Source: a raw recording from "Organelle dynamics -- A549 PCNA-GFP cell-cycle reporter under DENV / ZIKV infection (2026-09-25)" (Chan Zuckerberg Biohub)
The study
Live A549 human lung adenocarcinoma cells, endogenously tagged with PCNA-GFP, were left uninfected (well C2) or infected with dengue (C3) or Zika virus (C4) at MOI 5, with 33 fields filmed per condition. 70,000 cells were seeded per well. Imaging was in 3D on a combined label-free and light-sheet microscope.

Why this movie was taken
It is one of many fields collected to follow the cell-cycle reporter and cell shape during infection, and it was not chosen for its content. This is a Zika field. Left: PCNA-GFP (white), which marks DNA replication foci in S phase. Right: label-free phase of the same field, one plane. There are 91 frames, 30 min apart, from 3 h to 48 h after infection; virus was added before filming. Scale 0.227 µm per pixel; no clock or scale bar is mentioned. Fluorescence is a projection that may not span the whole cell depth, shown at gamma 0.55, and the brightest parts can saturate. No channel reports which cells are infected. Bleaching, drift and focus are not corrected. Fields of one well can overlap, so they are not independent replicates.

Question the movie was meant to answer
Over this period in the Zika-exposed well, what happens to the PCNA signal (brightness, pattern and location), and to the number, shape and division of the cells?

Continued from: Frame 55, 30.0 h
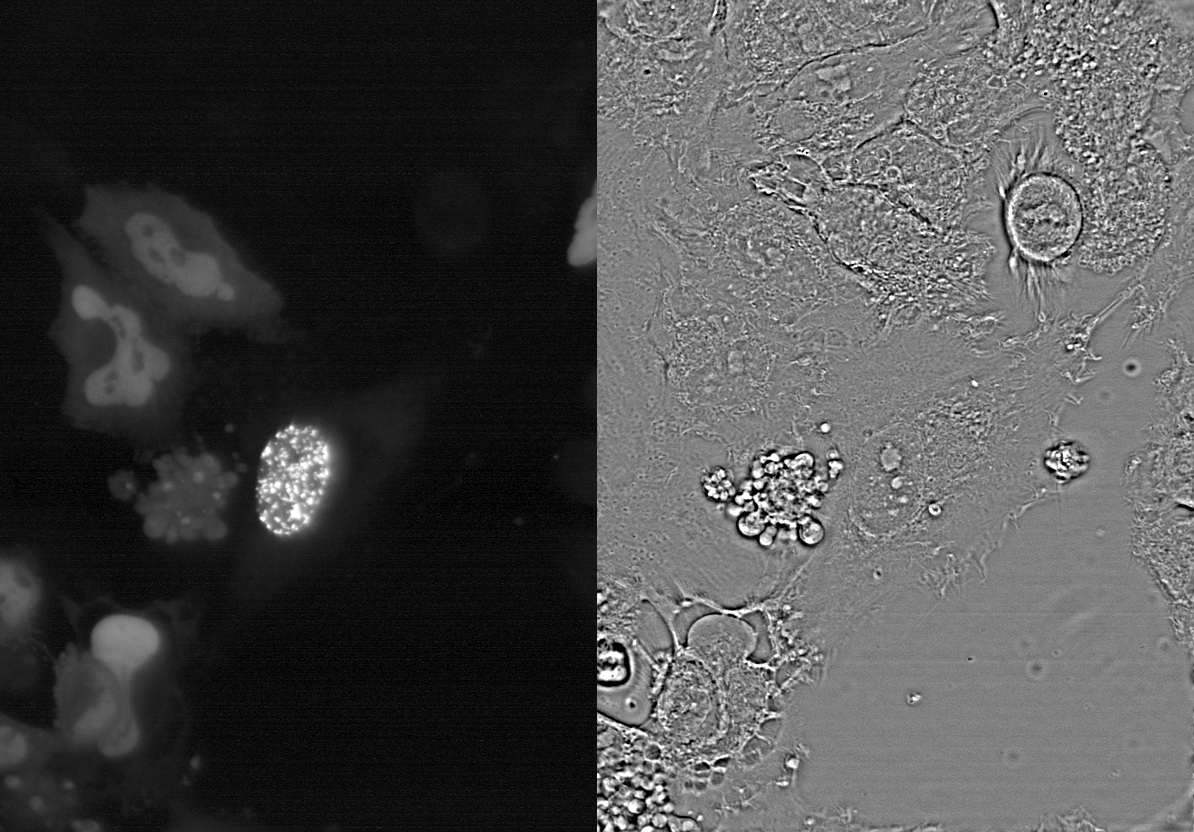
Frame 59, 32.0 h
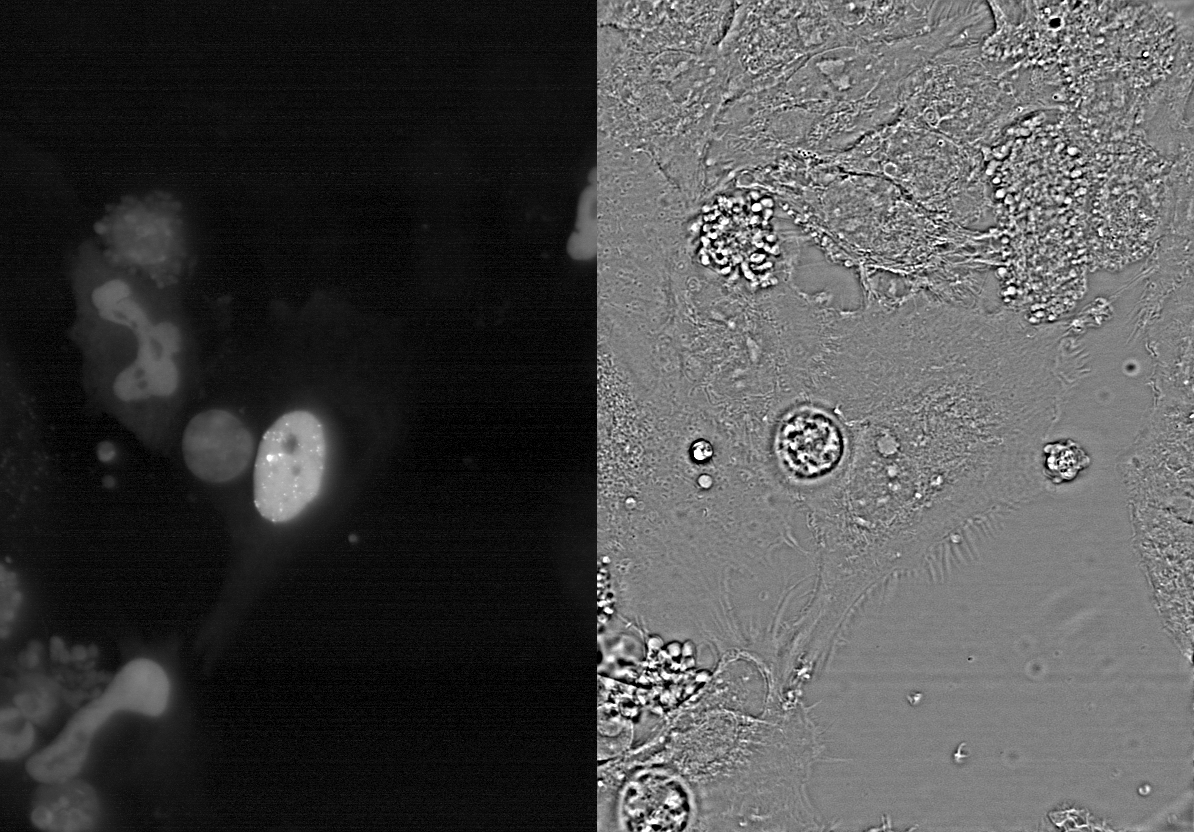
Death is now spreading through the PCNA-positive cells. The upper-left cell's remaining daughter is still spread at 30.5 h but has collapsed into PCNA-containing blebs by 31 h, about 5 h after its PCNA began to leak. At least one cell beside the leaky G2 cell does the same at 30.5 h. Leakage may therefore precede death, but is not required: its sister, dead by 30 h, showed no comparable step of leakage beforehand. That sister's blebs merge into a smooth, granular sphere by 31.5 h, and the lower-edge dying cell does likewise by 31 h, suggesting secondary necrosis, when apoptotic remains lose osmotic control and swell. Zika is a plausible cause, still unproven.

The 11.5 h entrant meanwhile completes bulk replication after about 20.5 h: its large foci thin out at 31.5 h, and only small points remain on refilled nucleoplasm at 32 h. The PCNA-dim metaphase cell splits into two blebbing daughters by 30.5 h, which respread but stay beaded. The leaky G2 cell survives and re-extends its margin, and its cytoplasmic PCNA falls again, from respreading, partial resealing or both. The middle cell's leaky daughter also survives.

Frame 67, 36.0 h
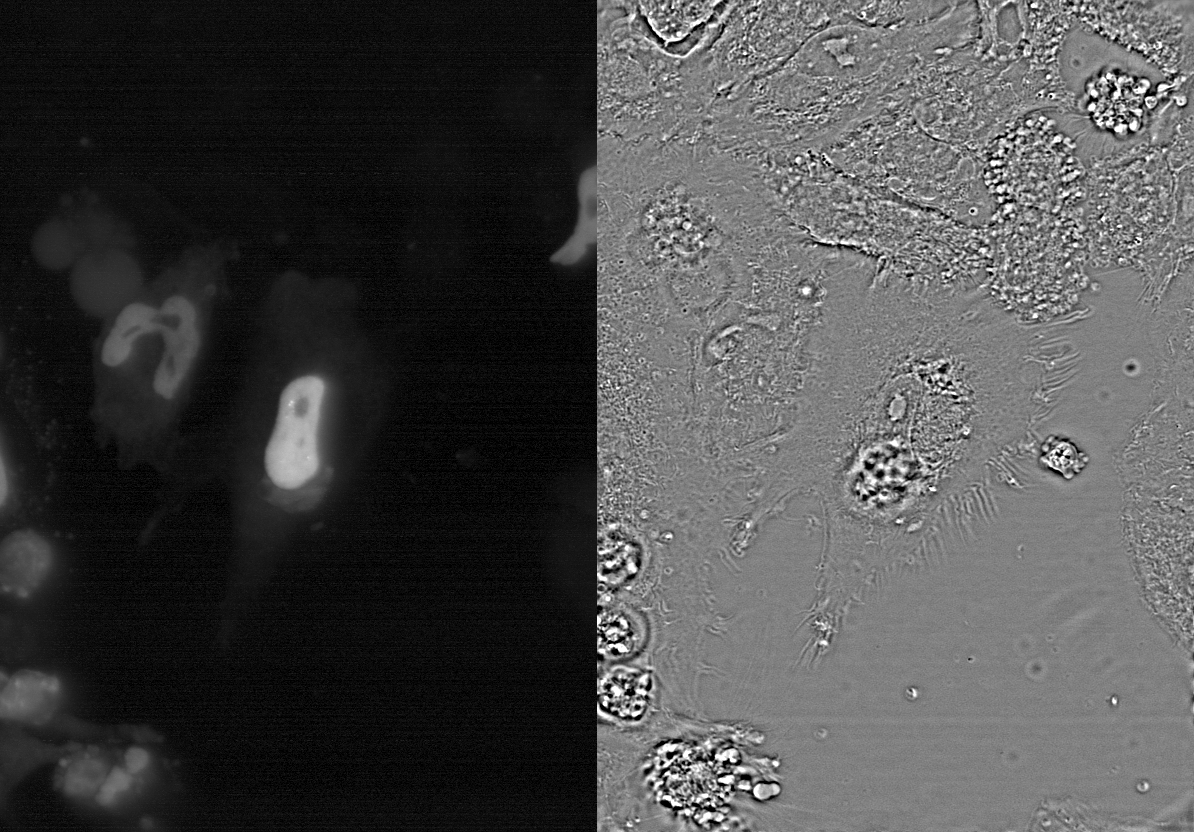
The 11.5 h entrant settles into a G2-like state even as deaths continue around it. Bulk replication ended by about 32 h, after 20.5 h, longer than in its lower neighbour; only a few points linger by 33.5 h and one or two by 36 h on otherwise smooth PCNA, perhaps late domains or repair sites. A dead neighbour's sphere is drawn against its nucleus, loses its halo and becomes a PCNA-dim crescent under the nuclear pole by 35.5 h; engulfment is possible, though overlap in projection is not excluded. The nucleus narrows and indents alongside it.

The leaky G2 cell still has its bent nucleus at 35 h but has collapsed into PCNA-containing blebs by 35.5 h, about 8 h after leakage began and 13 h after finishing S phase without dividing. This second case strengthens leakage as a prelude to death. A PCNA-dim upper cell blebs abruptly at 36 h. The dead upper-left daughter's remains swell into smooth spheres by 35.5 h and dim, consistent with secondary necrosis and lost membrane integrity.

The middle cell's leaky daughter survives, its nucleus curling into a horseshoe around perinuclear cytoplasm. That shape fits a Zika compartment, but infection remains unmarked.

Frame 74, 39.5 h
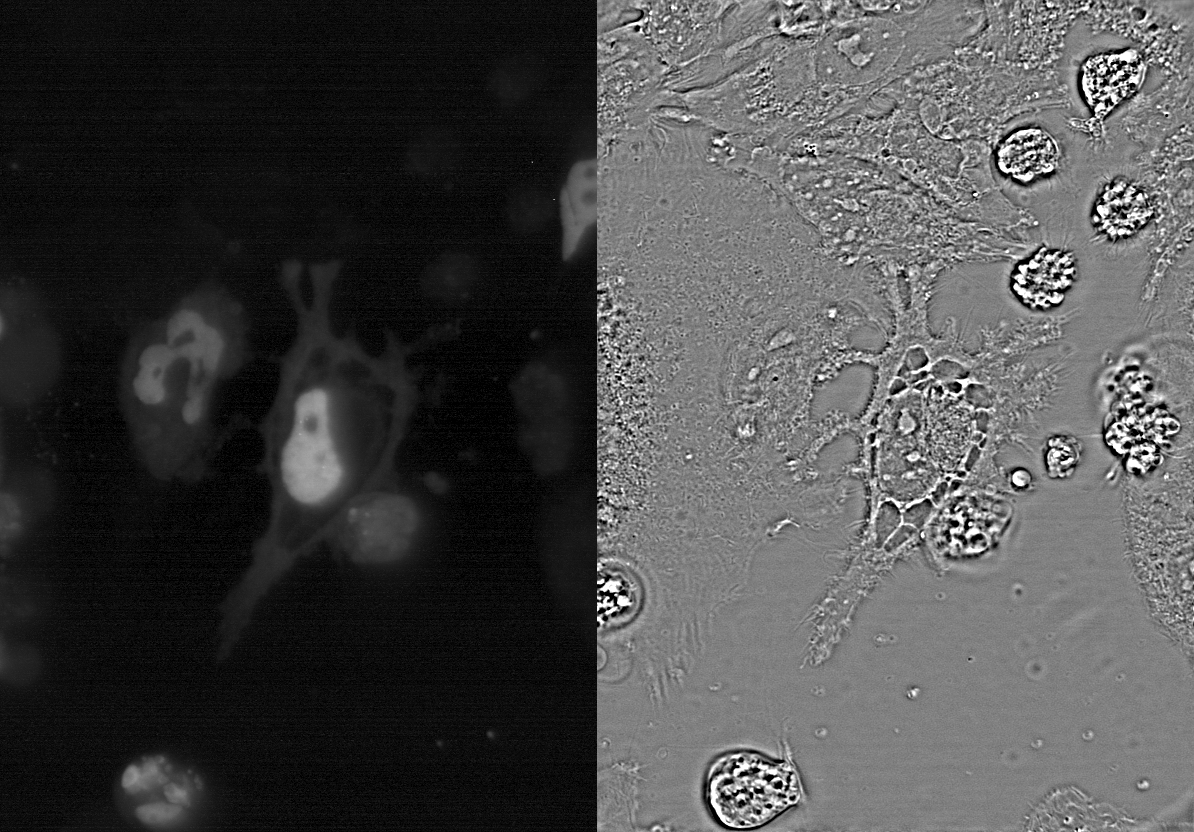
The 11.5 h entrant, which reached a G2-like state, now develops severe vacuolation. Vacuoles already clustered at one end of its granular perinuclear zone multiply until they ring that zone and the nucleus by 38 h, and appear as PCNA-free holes in the cytoplasm. Its broad lamella then withdraws into branched arms by 39.5 h. Cytoplasmic PCNA brightens, through leakage, thickening as the cell retracts, or both, but the nucleus stays bright with a few persistent points. In other work Zika causes ER-derived, paraptosis-like vacuolation, and the PCNA-poor perinuclear zone would suit a replication compartment; this is the strongest hint of infection so far, still unmarked. The dead sphere slides out from under the nucleus by 37 h, making my engulfment suggestion unlikely.

Death accelerates among PCNA-dim cells. The two beaded neighbours, probably the 30.5 h daughters, collapse one after the other, by 37 and 39 h, and another rounds up by 39.5 h. None divides, favouring death over mitosis. The leaky horseshoe-nucleus cell survives.

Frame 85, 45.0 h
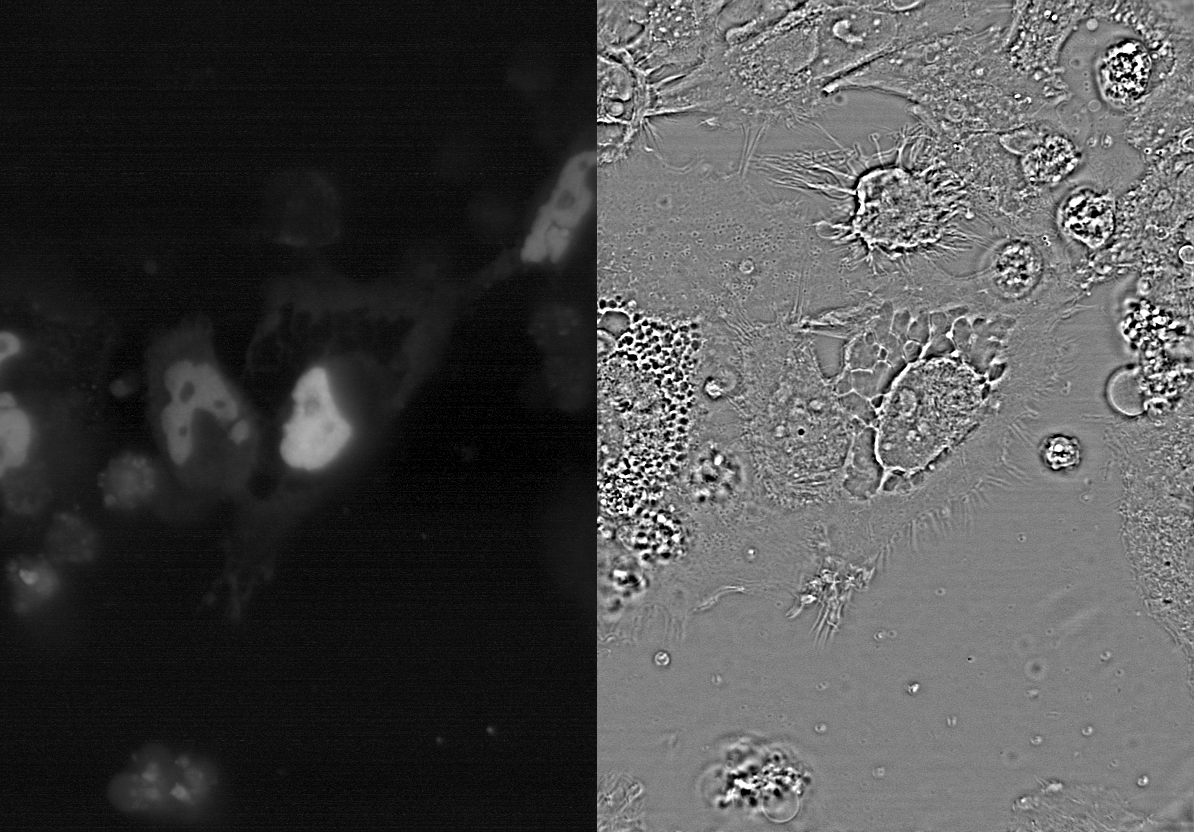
The 11.5 h entrant survives its vacuolation, so its retraction at 39.5 h was not the start of collapse. It re-spreads a broad lamella from 43 h as its long process shortens, and its cytoplasmic PCNA dims, suggesting that thickening caused part of the earlier brightening. Vacuoles enlarge into a PCNA-free honeycomb above the perinuclear zone, and the nucleus becomes angular and indented, probably under pressure. A neighbour packed with small dark bodies moves into view beside a PCNA-bright nucleus by 45 h. These look less like the entrant's large clear vacuoles than like the droplet clusters seen in some uninfected cells, so they add little evidence for Zika.

The leaky horseshoe nucleus pinches one arm: it thins by 40.5 h to a faint neck with a PCNA-containing lobe at its end, without mitosis; whether the lobe separates is unresolved. A weakened lamina under cytoskeletal force could do this. Yet the cell remains alive over 17 h after leakage began, so leakage does not commit a cell to rapid death.

The dead sphere detaches by 41 h, and other remains disintegrate. A PCNA-dim upper cell retracts abruptly by 45 h, blebbing on fibres; death or mitosis is possible. No division or replicating nucleus is visible.

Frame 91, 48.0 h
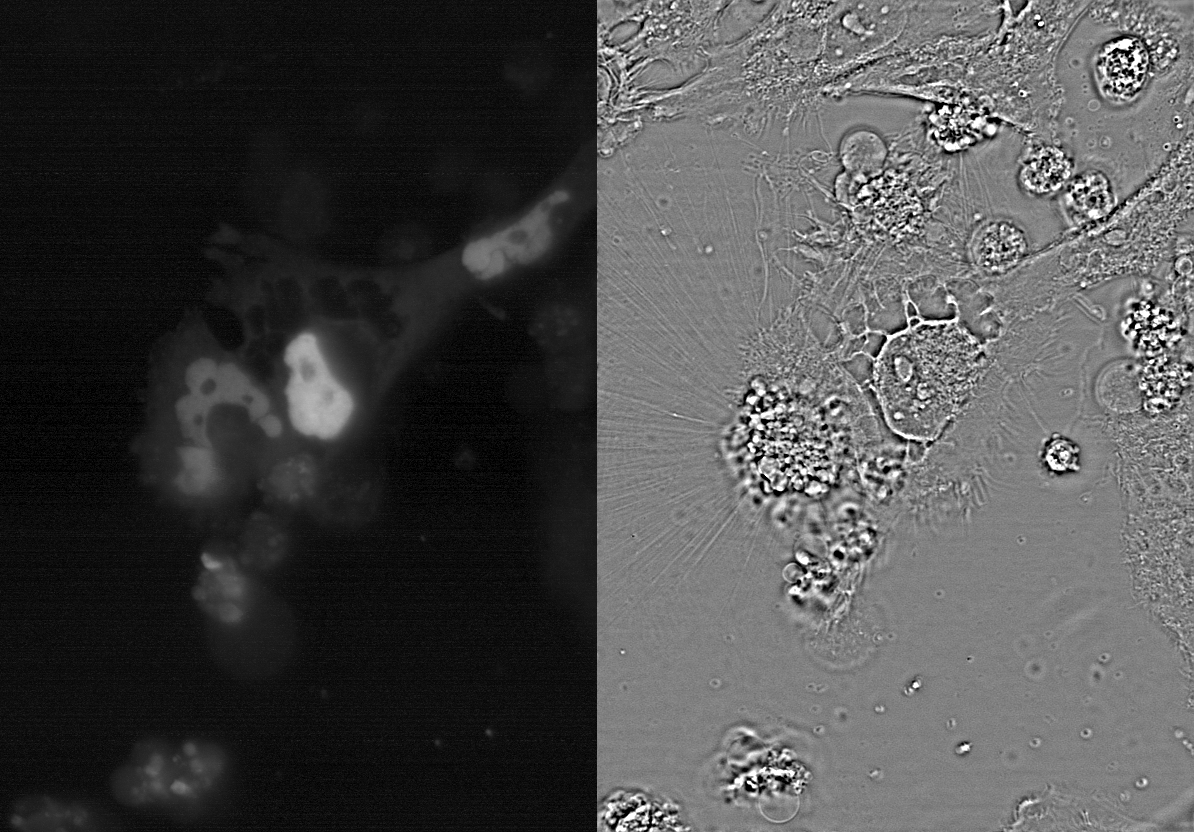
The neighbour packed with dark bodies collapses. A PCNA haze appears beside its bright nucleus by 46 h, suggesting leakage or a swelling bleb. It is still spread at 47.5 h, but by 48 h it is a granular mass against the horseshoe-nucleus cell, with long radial retraction fibres marking its former footprint. Adhesions held while the cytoskeleton contracted, probably pulling nearby dead bodies along. Because such bodies also occur in uninfected cells, this does not link Zika vacuoles to death.

The PCNA-dim upper cell swells a smooth bleb by 46.5 h and never divides, favouring death over mitosis, and another collapses nearby by 48 h.

The surviving PCNA-positive cells have stopped cycling. The 11.5 h entrant keeps large PCNA-free vacuoles and a smooth, G2-like nucleus, without entering mitosis 16 h after bulk replication ended. The leaky horseshoe nucleus also persists, 20 h after leakage began, though the collapsed mass now overlaps it. Its sister, which had migrated to the field edge, is alive beside the entrant. Neither of these daughters has shown replication foci in the 30 h since division. Early cycling has given way to leakage, death and stalled survivors, consistent with Zika but unproven without an infection marker.

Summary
PCNA-GFP follows each nucleus through the cell cycle: the clamp loads onto replicating DNA as foci, returns to a smooth nucleoplasmic pool in G2, and floods the cell when the envelope breaks down at mitosis. Until about 24 h, cells cycle. Two G1 cells enter S phase, at about 6 and 11.5 h. Upper cells finish replication at 13.5 and 15 h, three PCNA-bright cells divide between 15.5 and 24 h, and PCNA-dim cells divide at 4 and 11.5 h. None of the PCNA-bright cells' daughters that can be followed clearly enters S phase; two are followed for 30 h.

Nuclei then bend and lobe. Between 25 and 27.5 h, PCNA abruptly enters the cytoplasm of three cells that are not dividing. Clear apoptosis-like collapse begins at 30 h and spreads, while the 11.5 h entrant ends an approximately 20.5 h S phase, becomes vacuolated from 36 to 39.5 h, and survives in a G2-like state. By 48 h, dead bodies are abundant. Zika replication in the cytoplasm, causing ER and nuclear-envelope damage, is a plausible driver, but infection is unmarked.

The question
This movie answers the descriptive question. Replication foci are common at 3 and 13.5 h, remain in fewer nuclei at 20.5 h, stand out in one at 30 h, and are absent by 48 h. PCNA shifts from mainly nuclear to partly cytoplasmic, then into dying fragments; absolute brightness is unreliable because bleaching, focus and cell thickness vary. Cells divide normally early, the last resolved division being at 30.5 h, then retract and bleb. Living cells clearly decline, although migration across the field edge prevents a reliable count.

Three uninfected fields imaged the same way keep replicating and dividing and fill in, with only occasional deaths in the frames sampled. Light damage alone is therefore unlikely. Another Zika field shows similar bent nuclei, cytoplasmic PCNA and death, but a third keeps a nearly continuous layer with scattered deaths, so the response varies. With one well per condition and no infection marker, the cause is still not proven.

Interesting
PCNA leaves intact-looking nuclei without mitosis: its cytoplasmic share roughly doubles or triples within an hour in three cells (25 to 27.5 h). Two collapse about 5 and 8 h later; the third lives at least 20 h. A residual cytoplasmic pool after division is not the sign, since uninfected daughters keep one for hours. I am fairly sure of the redistribution, unsure of its cause; dengue and Zika viruses alter nucleoporins in other work (PMC7354628). NLS-mCherry, pore and lamin markers with viral-antigen staining would test it.

Survivors stall. Two sister cells stay smooth for 30 h after division, whereas most uninfected daughters followed enter S phase 4.5 to 17 h after division (one had not after 15 h). One cell dies 13 h into G2 and another waits 16 h without dividing, against about 2 to 5 h in earlier and uninfected cells. I am moderately sure of the slowing. Cyclin and p21 reporters with antigen staining would show whether infected cells arrest.

S phases timed from start to end last about 16.5 and 20.5 h. Five uninfected ones last about 12 to 17 h, so only the second looks long; confidence is low. EdU incorporation and γH2AX would test for slowed forks.

Nuclei curl around PCNA-poor perinuclear zones, and one cell gains large clear vacuoles. Replication compartments or a cytoskeletal cage may deform nuclei; small dark bodies in a neighbour also occur in uninfected cells. ER and dsRNA labelling would separate these.

